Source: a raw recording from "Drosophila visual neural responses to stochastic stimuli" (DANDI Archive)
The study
The authors alter ion channel expression in single cell types of the fly motion-detection circuit and image direction-selective T4 (light edges) and T5 (dark edges) neurons, to ask how the timing of their inputs relates to speed tuning.

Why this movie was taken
It is one of many recordings in the collection, not chosen for what it shows. By its label (T4T5_GC6f_CacRNAi) it is a genetic control: a cac RNAi transgene with no target cell type. A living female fly's optic lobe is imaged by two-photon microscopy (930 nm); T4 and T5 express GCaMP6f, brighter when calcium rises. Left panel: fluorescence, fixed contrast. Right panel: dF/F against each pixel's 25th percentile in this clip, from -27.7% (black) to +213.3% (white), dim pixels damped. The clip is raw frames 1-780 of 12762, four averaged per frame, 195 frames, 0-59.69 s at the stated 13 Hz (a series header says 3 Hz, taken as an error). 1 px smoothing, enlarged 2x; scale not recorded. Stored frames appear already motion-corrected, so black margins or jumps may occur; bleaching is uncorrected. Visual stimuli were used in the session, but what was shown, and when, is not stored. Horizontal stripes or uniform flicker are probably stray stimulus light.

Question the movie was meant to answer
Does T4/T5 calcium fluorescence change in this control fly during the clip, and if so, where and when?

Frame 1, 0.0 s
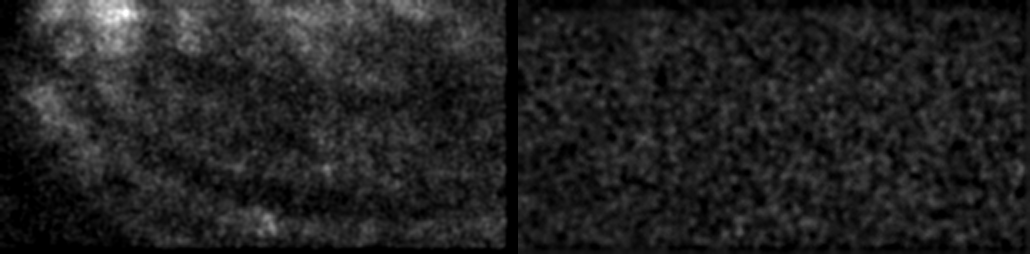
T4 and T5 neurons are the first strongly direction-selective cells in the fly's visual pathway. From other work, T4 dendrites in the medulla compare light-edge signals from inputs such as Mi1, Tm3, Mi4 and Mi9, while T5 dendrites in the lobula compare dark-edge signals from Tm1, Tm2, Tm4 and Tm9. Because these inputs differ in position and timing, motion in one direction depolarizes the cell best, calcium enters through voltage-gated channels, and GCaMP6f brightens. The axons then sort by preferred direction into four lobula plate layers. The study changes input timing by altering channels such as Cacophony, the presynaptic calcium channel. Here the RNAi has no target cell type, so the circuit should be working normally, and the clip asks when and where its calcium rises.

At the start the T4/T5 population looks near rest. Resting GCaMP6f outlines curved bands of neuropil separated by a darker strip, probably layered arbors, with brighter clumps at one edge that could be denser processes or cell bodies; the neuropil cannot be named with confidence from this frame. The dF/F map holds only fine, scattered grain, close-up included, as expected from photon noise, with no layer or cluster of terminals active together.

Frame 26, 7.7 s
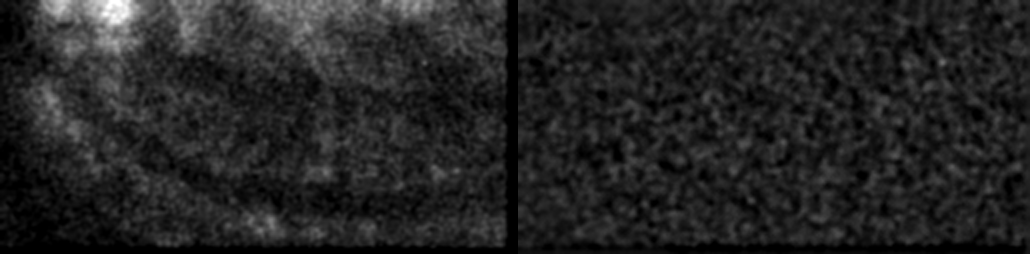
The T4/T5 population stays near its resting calcium level through these 7.7 s. The same curved bands and bright clumps keep their relative brightness, and the dF/F map still shows only grain that changes from moment to moment, with no layer or group of terminals rising together. A brief bright strip along one border at 1.2 s follows the image edge rather than any arbor, so it is probably a motion-correction margin.

In other work, T4 and T5 fire little to a static or uniform scene, because their inputs need moving contrast to bring the cell to the point where calcium channels open. The quiet therefore fits a fly seeing no effective motion here, such as a blank screen before stimulation, though the stimulus record is missing. Weak responses buried in noise, or brief ones between the sampled moments, remain possible. Steady activity would also be hidden, since dF/F shows only departures from each pixel's own baseline.

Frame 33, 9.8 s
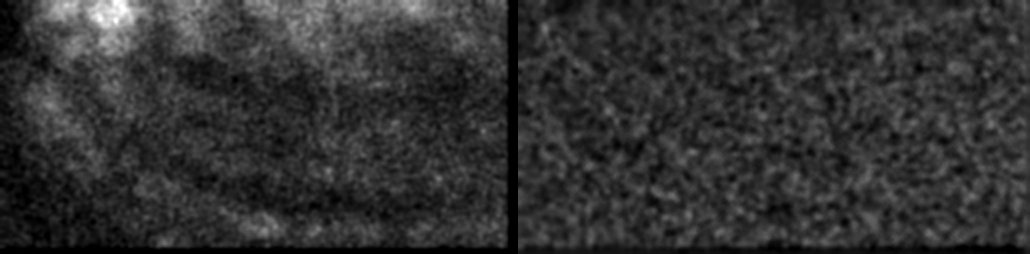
The T4/T5 population still shows no calcium response that can be tied to particular arbors, but the recording is no longer flat. Up to about 8.3 s the neurons stay at rest as before. From about 8.6 s the dF/F map lifts broadly, reaching about 19% above baseline by 9.8 s; the darker strip between the bands of neuropil partly fills in, and the brightest clumps gain little in relative terms.

Calcium entering through T4/T5 channels should raise GCaMP6f most in the labelled dendrites or terminals, and directional motion should favour some layers over others. Here the unlabelled area outside the outer band brightens by about as many raw units as the neuropil does, so light is being added everywhere alike. That is best explained by stray light from a display becoming steadily brighter, since a constant offset changes dF/F least where baseline fluorescence is high. A focus shift would not brighten empty tissue and arbors equally. If a bright edge is spreading over the screen, which is a guess, a local rise in the columns it crosses would be the sign that the neurons are responding.

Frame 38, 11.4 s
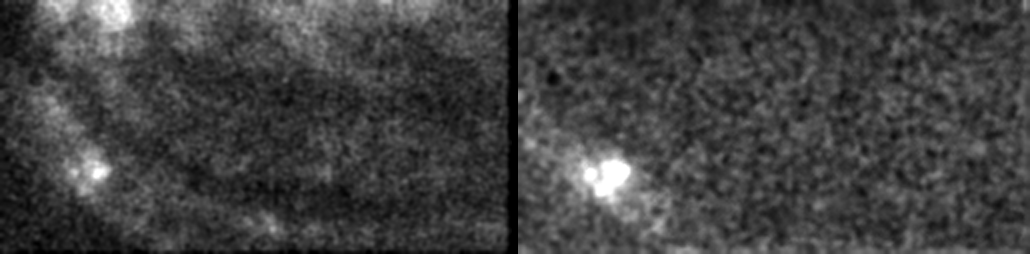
A small group of T4/T5 processes now shows the first clear calcium rise of the clip. The labelled bands follow only the diffuse lift, about 26% by 10.8 s, until then. At 11.1 s GCaMP6f brightens along the stretch of the outer curved band nearer the bright clumps, and by 11.4 s that stretch is already fading while a compact, lobed cluster just beyond it reaches the top of the dF/F scale, about 155% above rest once the stray light is taken off. Neighbouring bands do not join in and keep their positions, so tissue movement is an unlikely cause.

A jump within about 0.3 s fits calcium entering through voltage-gated channels after strong depolarization. T4/T5 arbors map visual space, so the cluster is probably one or a few neighbouring columns driven by a local edge moving in their preferred direction, and the early handover suggests the edge is moving away from the clumps. The rise comes while the background light is still climbing, as expected if a bright edge is crossing the screen. Spontaneous firing cannot be excluded without the stimulus record.

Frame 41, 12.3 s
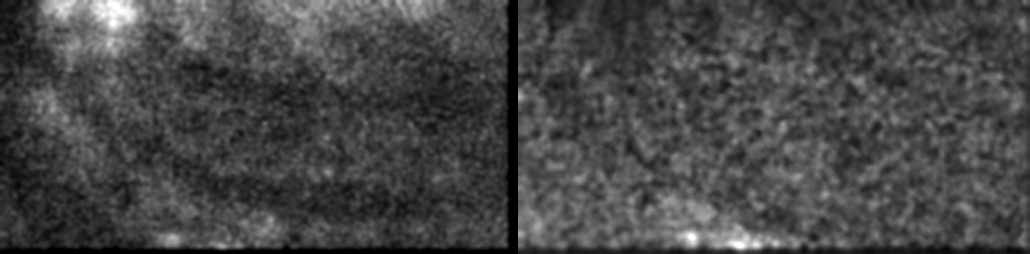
The calcium rise now passes from one group of T4/T5 processes to the next along the outer curved band, so neighbouring columns are activated in sequence. The cluster active at 11.4 s has mostly faded by 11.7 s, while the adjoining stretch peaks. By 12.0 s the peak lies farther along, leaving a weaker trail, and by 12.3 s only a low rise and spots at the field's edge remain. There, cropping and a slight image shift make its strength uncertain.

The band's resting outline stays put, so activity moved rather than tissue. Because T4/T5 arbors map visual space, a local edge or bar sweeping across the eye probably drives each column in turn, and the fast decay suggests that drive lasts only briefly at each point. This makes isolated spontaneous firing, raised earlier, less likely. The inner bands stay quiet, as expected if they prefer other directions, though that remains a guess without stimulus records.

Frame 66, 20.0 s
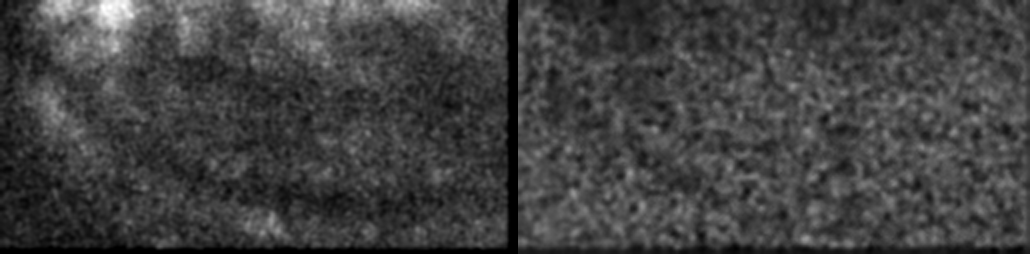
The T4/T5 processes that had fired in sequence are back at resting calcium by 13.5 s, and no group of arbors visibly rises again through 20.0 s. The last of the wave is still at the field border at 12.6 s, when one small inner spot also brightens for a single frame, about 55% above rest; both are gone or nearly so by 12.9 s. A small bright spot remains on the outer band in raw fluorescence but has no matching dF/F signal, so it is probably a denser or more strongly labelled process rather than a cell still active.

Recovery within about 1.2 s fits channels closing as drive ends, with calcium then pumped out and buffered. GCaMP6f itself takes a few tenths of a second to dim, so the calcium probably fell sooner.

The diffuse lift, by contrast, levels off at about 40% as the wave ends and holds there through 20.0 s. It adds nearly the same raw signal to empty tissue, dim strips and the brightest clumps, which calcium in arbors could not do, so it is stray light from a display that has become and stayed bright. T4/T5 are silent under this steady light, in keeping with cells that need local moving contrast; in other work they hardly respond to full-field flashes (PMC13211874).

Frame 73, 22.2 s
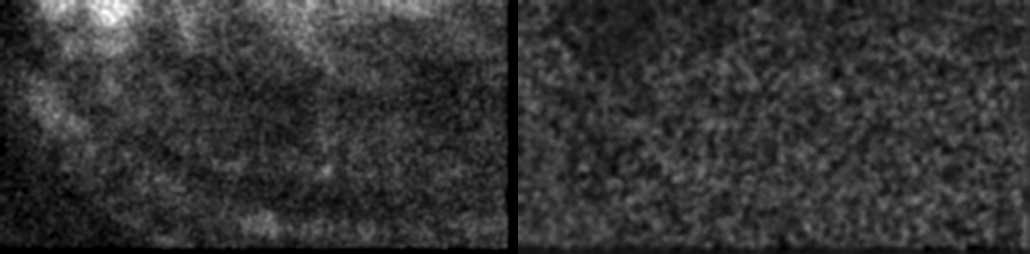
The T4/T5 neurons stay near resting calcium through 22.2 s, with no group of arbors producing a rise like the wave at 11.4 to 12.3 s. A faint patch beside the outer curved band around 20.6 to 20.9 s is weak, barely above the grain and gone by 21.5 s, so it cannot be separated from noise.

What does change is a diffuse fall in signal, from about 39% above baseline at 20.3 s to about half that at 22.2 s. It spans the neuropil and the dark area outside the outer band, while the bands and bright clumps stay distinct. Calcium leaving T4/T5 processes should dim the labelled arbors most, so a loss that ignores their borders is probably reduced stray light from the display, the reverse of the lift that began near 8.6 s. The fall is gradual, taking seconds, so it fits a dark region spreading over the screen better than a display switched off. If so, a dark edge may be approaching the columns seen here, though that is a guess. The neurons have not yet responded to the change.

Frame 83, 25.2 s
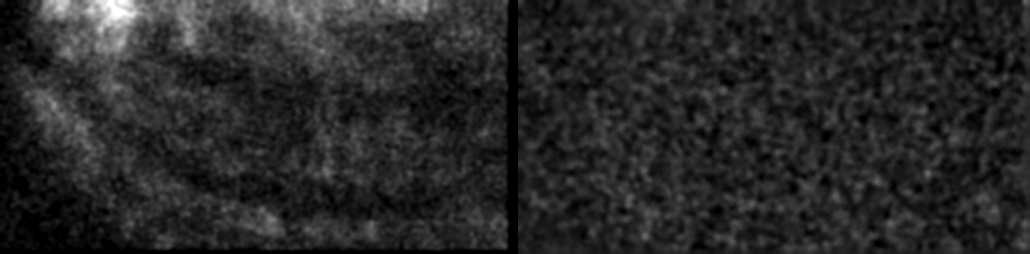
A second wave of calcium crosses the T4/T5 processes, again activating neighbouring groups in sequence and moving away from the bright clumps. The outer curved band is quiet at 22.8 s. At 23.1 s the stretch nearest the clumps rises strongly, by about 90%, and the clumps themselves brighten too; by 23.7 s a weaker peak lies farther along, and by 24.3 s it has reached the field border. It is gone by 24.6 s, either decayed or out of view, and the cells are at rest at 25.2 s. The band holds its position, so this is activity rather than tissue movement.

Processes inside the outer band join in step. A compact spot near the clumps reaches about 70% above rest at 23.4 to 23.7 s, and a faint patch lies farther along at 24.0 to 24.3 s. That spot did not respond to the first wave, so my suggestion that the inner bands prefer other directions now looks less secure.

The first wave ran while the background light was climbing; this one runs while it is falling, toward baseline by 25.2 s. A light edge and then a dark edge sweeping the same way would explain both. The inner spot may then belong to cells tuned to dark edges, such as T5, but this is a guess.

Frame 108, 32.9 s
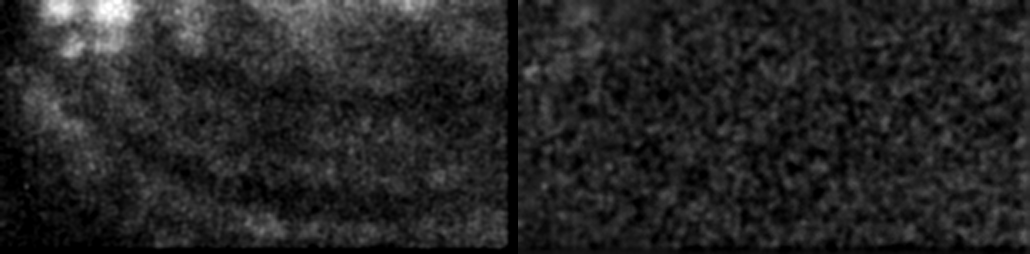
The T4/T5 neurons rest after the second wave: through about 30.5 s no stretch of the outer curved band rises and nothing travels along it, so that wave, like the first, left no lasting activity. The diffuse light is back to baseline by about 27 s.

From about 31.4 s a weak rise appears at the end of the outer band nearest the bright clumps. It peaks at 32.3 s, about 35% above rest, and has mostly gone by 32.9 s, when the clumps beside it are at their own weak maximum. It is well below the wave peaks and builds over about a second, whereas strongly driven processes jumped within about 0.3 s. The tissue does not move sideways measurably at this time, so lateral displacement does not explain it. Modest calcium entry in these processes is possible, but the clumps also look sharper at 32.9 s, so a small change of focus in depth cannot be excluded.

The two waves began about 12 s apart. If a repeating stimulus drives them, which is a guess, another could start near 35 s; absence then would weaken that idea.

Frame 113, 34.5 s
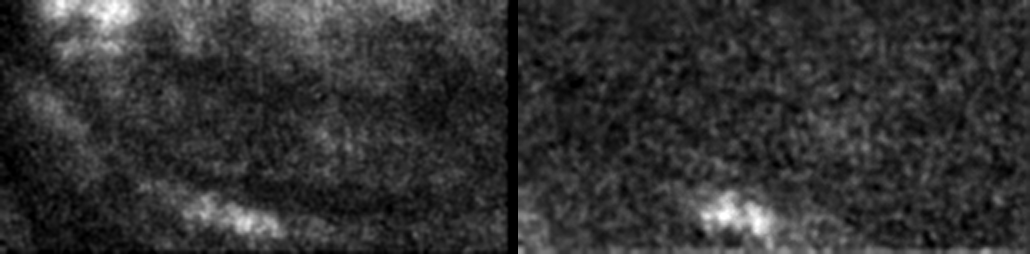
A third wave of calcium crosses the T4/T5 processes, this time in the opposite direction, toward the bright clumps. At 33.2 s GCaMP6f rises on the inner band far from the clumps, with a weaker rise on the facing outer band. The inner peak strengthens and shifts clumpward by 33.5 s, then weakens. By 34.2 s the outer band brightens farther along, and at 34.5 s a strong cluster there extends closer to the clumps, while the inner processes keep only a faint patch. The diffuse background light starts climbing again over the same 1.3 s, to about 14%, as it did before and during the first wave.

Successive columns are probably driven by an edge, likely a light one, moving the other way across the eye. Strong outer-band activity with both directions of travel argues against one preferred direction there; it may hold intermingled dendrites of several subtypes, or closely spaced layers. The clear inner response corrects my suggestion that those bands are quiet to this stimulus. Starting about 10 s after the second wave, it supports repeated stimulation.

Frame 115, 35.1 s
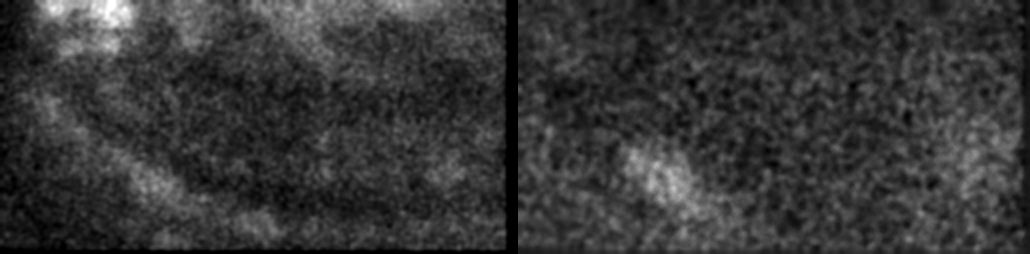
The third wave keeps moving toward the bright clumps along the outer curved band, as each group of T4/T5 processes hands over to its neighbour and then recovers. The cluster active at 34.5 s is only a fading tail at 34.8 s, when the peak lies in the adjoining stretch. By 35.1 s the rise has advanced again but is weaker and broader, and the first cluster is close to baseline. This continued clumpward travel confirms that the wave runs opposite to the first two.

An edge leaving each column's receptive field would end its depolarization, and GCaMP6f would dim as calcium is cleared. The weaker peak may mean that drive is falling, or that a brighter baseline here reduces dF/F.

A second group is starting to respond at the same time, in the inner neuropil far from the clumps. Its rise is faint at 34.8 s and about 45% above rest at 35.1 s after the diffuse background, now about 22% and still climbing, is taken off. The image moves far too little to produce it, so this is probably an edge reaching columns that view another part of the scene while the wave is still on the outer band.

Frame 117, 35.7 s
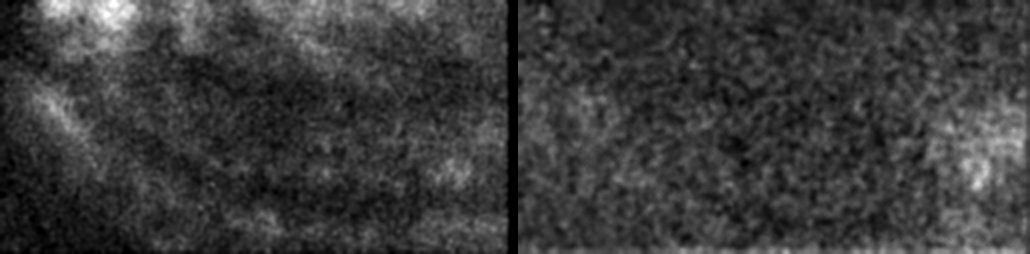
The third wave is ending on the outer curved band while T4/T5 processes in the inner neuropil, far from the bright clumps, become more active. At 35.4 s the outer rise reaches the stretch nearest the clumps as a small spot with a patchy trail, though a distorted frame makes its detail unreliable. At 35.7 s a last small cluster is still active there, about 25% above rest and matched by a bright streak in raw fluorescence. Its dF/F looks faint because this stretch is bright at rest, so the same calcium entry changes it by a smaller fraction.

The inner patch strengthens over successive frames and gains a compact peak at 35.7 s, about 85% above rest and matched by a brighter spot in raw fluorescence, continuing the onset seen at 35.1 s. The background light stops climbing at about 26%.

The third wave also began in the inner neuropil far from the clumps, about 2.5 s earlier. A second edge, perhaps the trailing edge of a bar, may be entering the same part of the visual field, but this is a guess. Clumpward travel from here would support it.

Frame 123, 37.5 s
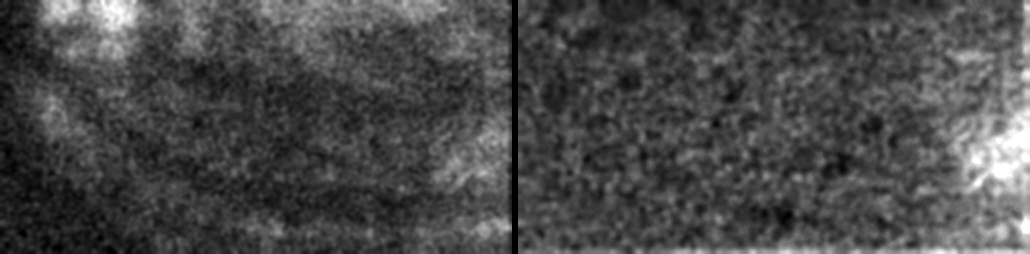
The inner T4/T5 processes far from the bright clumps stay active and are then driven again, much harder. Their compact peak of 35.7 s weakens, but the response moves outward and is strongest beside the field border at 36.0 to 36.3 s; by 36.9 s it has fallen to between a quarter and a half of its peak. It did not travel clumpward, so my suggestion that a second edge was entering and would follow the third wave's path is not supported.

A new rise starts at 37.2 s and by 37.5 s is near the top of the dF/F scale, with the same region brighter in raw fluorescence. That jump within about 0.3 s fits strong depolarization and rapid calcium entry. The far end of the outer curved band, at the same border, follows the same course and about doubles by 37.5 s, so both bands are driven there.

The background light held near 25% from 36.0 to 36.9 s and climbs again to about 37% as the new rise starts. A bright edge advancing, pausing or being masked, and then advancing would explain both the two-step light and the two episodes of drive, but this is a guess. The active group is cut off by the border, which hides its full extent.

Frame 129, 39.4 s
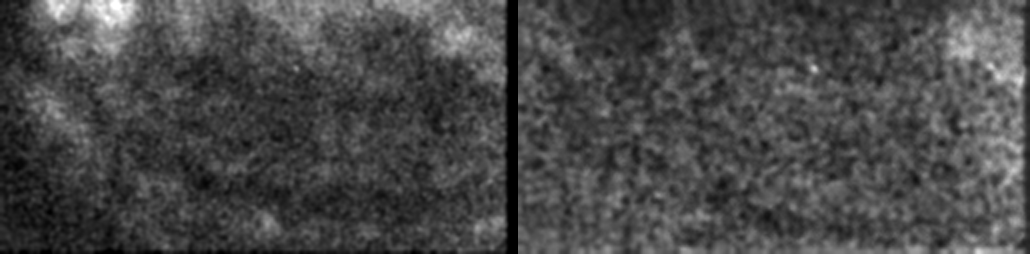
The inner T4/T5 processes far from the bright clumps stay strongly active for about a second, then recover. Their dF/F remains near the top of the scale through 38.2 s, drops by 38.5 s, and is down to under a third of its peak by 39.4 s. The peak stays in place with no clumpward travel, and the far end of the outer band rises and fades with it, so this is an episode at one edge of the field rather than another wave across the visible arbors.

The outer-band clusters faded within a frame or two, so these columns were probably driven for longer, perhaps by a slower feature or several in succession. The decay over about a second mixes the end of calcium entry with clearance and GCaMP6f's own slow dimming.

As this group fades, processes deeper along the same side take over. Small streaks from 38.2 s grow into a patch that at 39.4 s is about 85% above rest, in raw fluorescence as well. The image moves sideways far too little to explain it, so a new group is probably responding, as activity passes on to arbors viewing another point. The background light reaches its plateau, near 45%, by 38.8 s.

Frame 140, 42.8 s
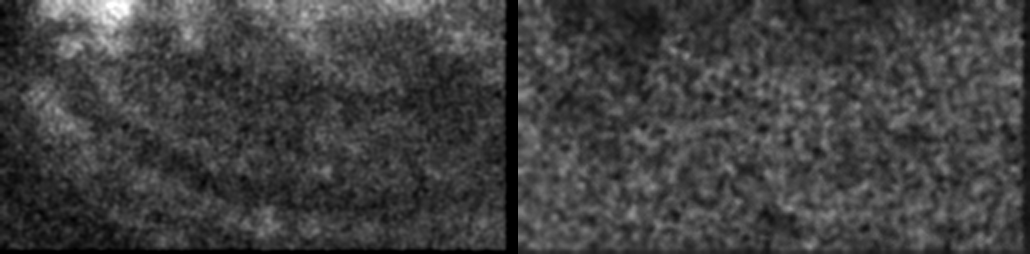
Calcium in the T4/T5 processes far from the bright clumps declines to rest, the deeper group last. That group peaks at 39.7 s, about 90% above rest, and is still a compact cluster at 40.0 s, with a weaker patch nearer the field border. It falls to about half by 40.9 to 41.2 s, and only a trace remains at 42.5 to 42.8 s; the matching spot in raw fluorescence dims with it, which supports falling calcium rather than noise. The inner group that fired first is down to a faint residue at 40.0 s and at rest by about 40.6 s, so the two groups were driven in turn rather than together.

The deeper group's decline, halving in about 1.3 s, is slower than after the waves. It probably combines weak, lingering drive to a few columns with calcium clearance and GCaMP6f's own dimming.

The part of the outer curved band that the waves crossed stays quiet throughout, showing that this episode did not recruit those columns; only its far end, at the field border, shared in it and was fading until about 40 s. The background light holds near 40%.

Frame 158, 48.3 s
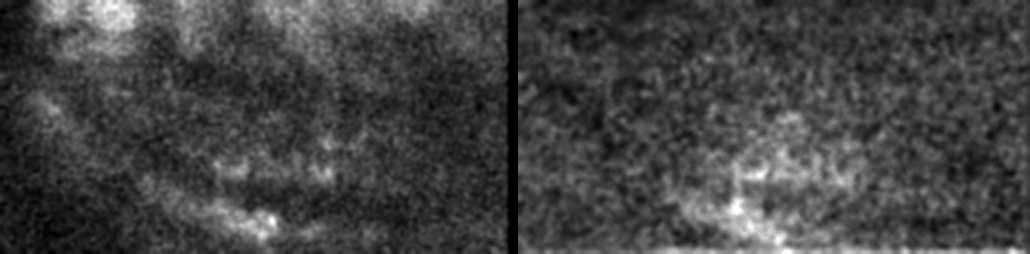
After about five seconds at rest, T4/T5 processes in the inner neuropil and the facing outer curved band become active together, beginning a fourth wave that runs toward the bright clumps. A weak inner rise far from the clumps is present from about 47.1 to 48.0 s. At 47.7 s a compact inner spot and a stretch of the outer band opposite it brighten; by 48.0 s the inner spot is about 120% above rest and the outer cluster is strong. By 48.3 s the inner activity has shifted clumpward and the outer cluster reaches closer to the clumps, with brighter raw fluorescence in both. The strip between them stays mostly near baseline, so the rise follows labelled arbors, unlike the diffuse light changes, and the tissue barely moves.

Matching positions along the two bands suggest that one visual feature drives arbors of the same or neighbouring columns in both, perhaps T4 and T5 or two compartments of the same cells; a faint link between them might be a connecting neurite. The onset, about 14 s after the third wave began, supports repeated drive. The steady background light starts to fall as the wave sets in, as in the second wave, so a dark edge moving clumpward is a likely cause.

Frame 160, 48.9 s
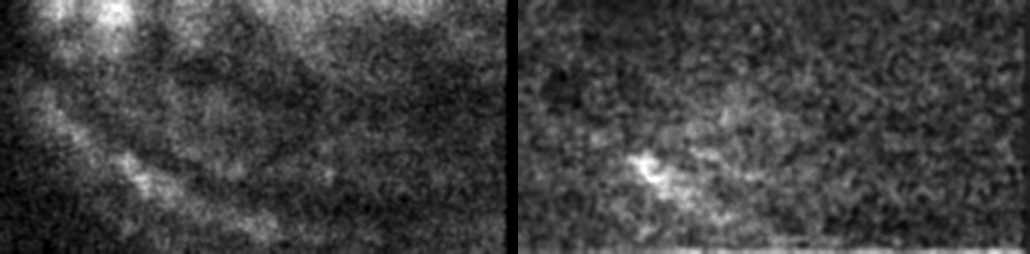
A fourth wave of calcium is now crossing the T4/T5 processes, again toward the bright clumps as in the third wave. The outer cluster active at 48.3 s becomes a trailing rise by 48.6 s, when a stronger peak appears closer to the clumps. By 48.9 s the peak has advanced a little further and the first cluster is nearly back to baseline, in raw fluorescence as well as dF/F. A slight distortion at 48.6 s blurs the exact step, but the handover is far larger than that shift.

The inner patches lose most of their signal over the same 0.6 s, and their faint remainder also lies closer to the clumps. Both bands therefore probably follow one edge crossing the same part of visual space, with each column depolarized only briefly and calcium then cleared. The faint link between the bands did not persist, so it is weak evidence for a connecting neurite.

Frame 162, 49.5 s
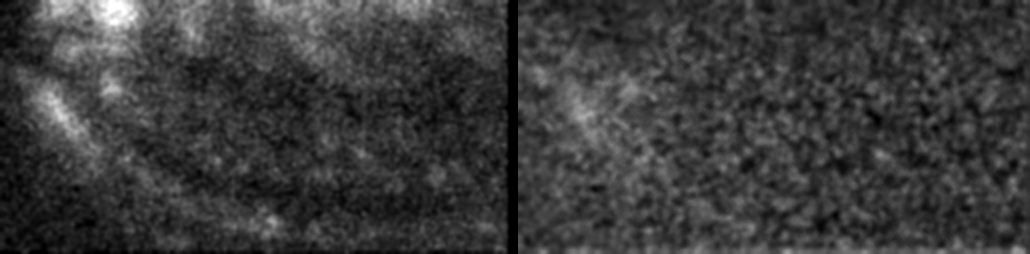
The fourth wave reaches the stretch of the outer curved band nearest the bright clumps, as the third did. By 49.2 s T4/T5 processes in that stretch hold a new compact peak, while the cluster active at 48.9 s is only a residue. By 49.5 s the peak is closer still to the clumps, about 50% above rest and seen as a bright streak in raw fluorescence. Its dF/F looks weak only because this stretch is already bright at rest.

The outer-band rise has travelled for nearly 2 s since it appeared, comparable to the roughly 2.5 s of the third wave, so an edge of similar speed probably drove both, each column recovering as the edge passes.

The inner patches crossed earlier are near baseline by 49.2 s, but the small inner spot near the clumps now jumps to about 65% above rest at 49.2 to 49.5 s. The same spot fired in the second wave, and not in the first or third. The background light is falling now and fell then, whereas it was rising in the other two, so these processes may belong to cells that prefer dark edges, such as T5, and may respond to both directions of travel; two mixed subtypes could do that. Inner processes far from the clumps, which fired as the third wave ended, remain quiet so far.

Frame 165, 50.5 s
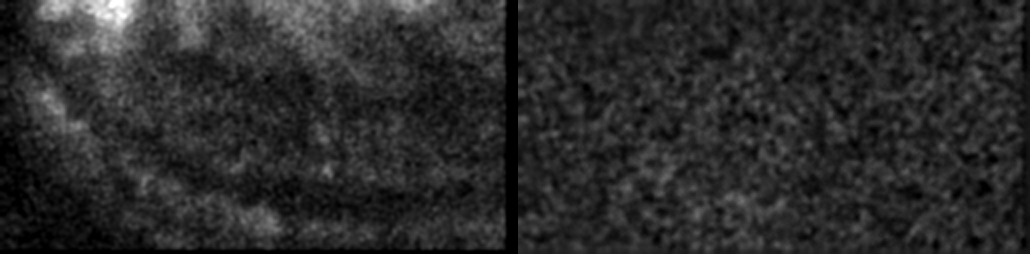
The T4/T5 processes return to resting calcium after the fourth wave. The rise nearest the bright clumps is still present at 49.8 s, about 35% above rest at the very end of the outer curved band, is a trace at 50.2 s, and is close to grain by 50.5 s. Drive to these last columns has probably ended, leaving calcium to be cleared and GCaMP6f to dim. Like the earlier waves, this one leaves no lasting activity.

The streak on that stretch dims with it but stays visible, as expected of processes that are strongly labelled at rest. The small inner spot near the clumps is gone by 49.8 s, so its response also lasted well under a second. Meanwhile the diffuse light falls fast, from about 28% at 49.5 s to 10% at 50.5 s, in empty tissue as well as in the arbors, so stray light from the display is the likely cause.

Inner processes far from the clumps stay quiet a second after the wave ended. They had fired almost immediately after the third, so that later response is probably not an automatic consequence of a wave.

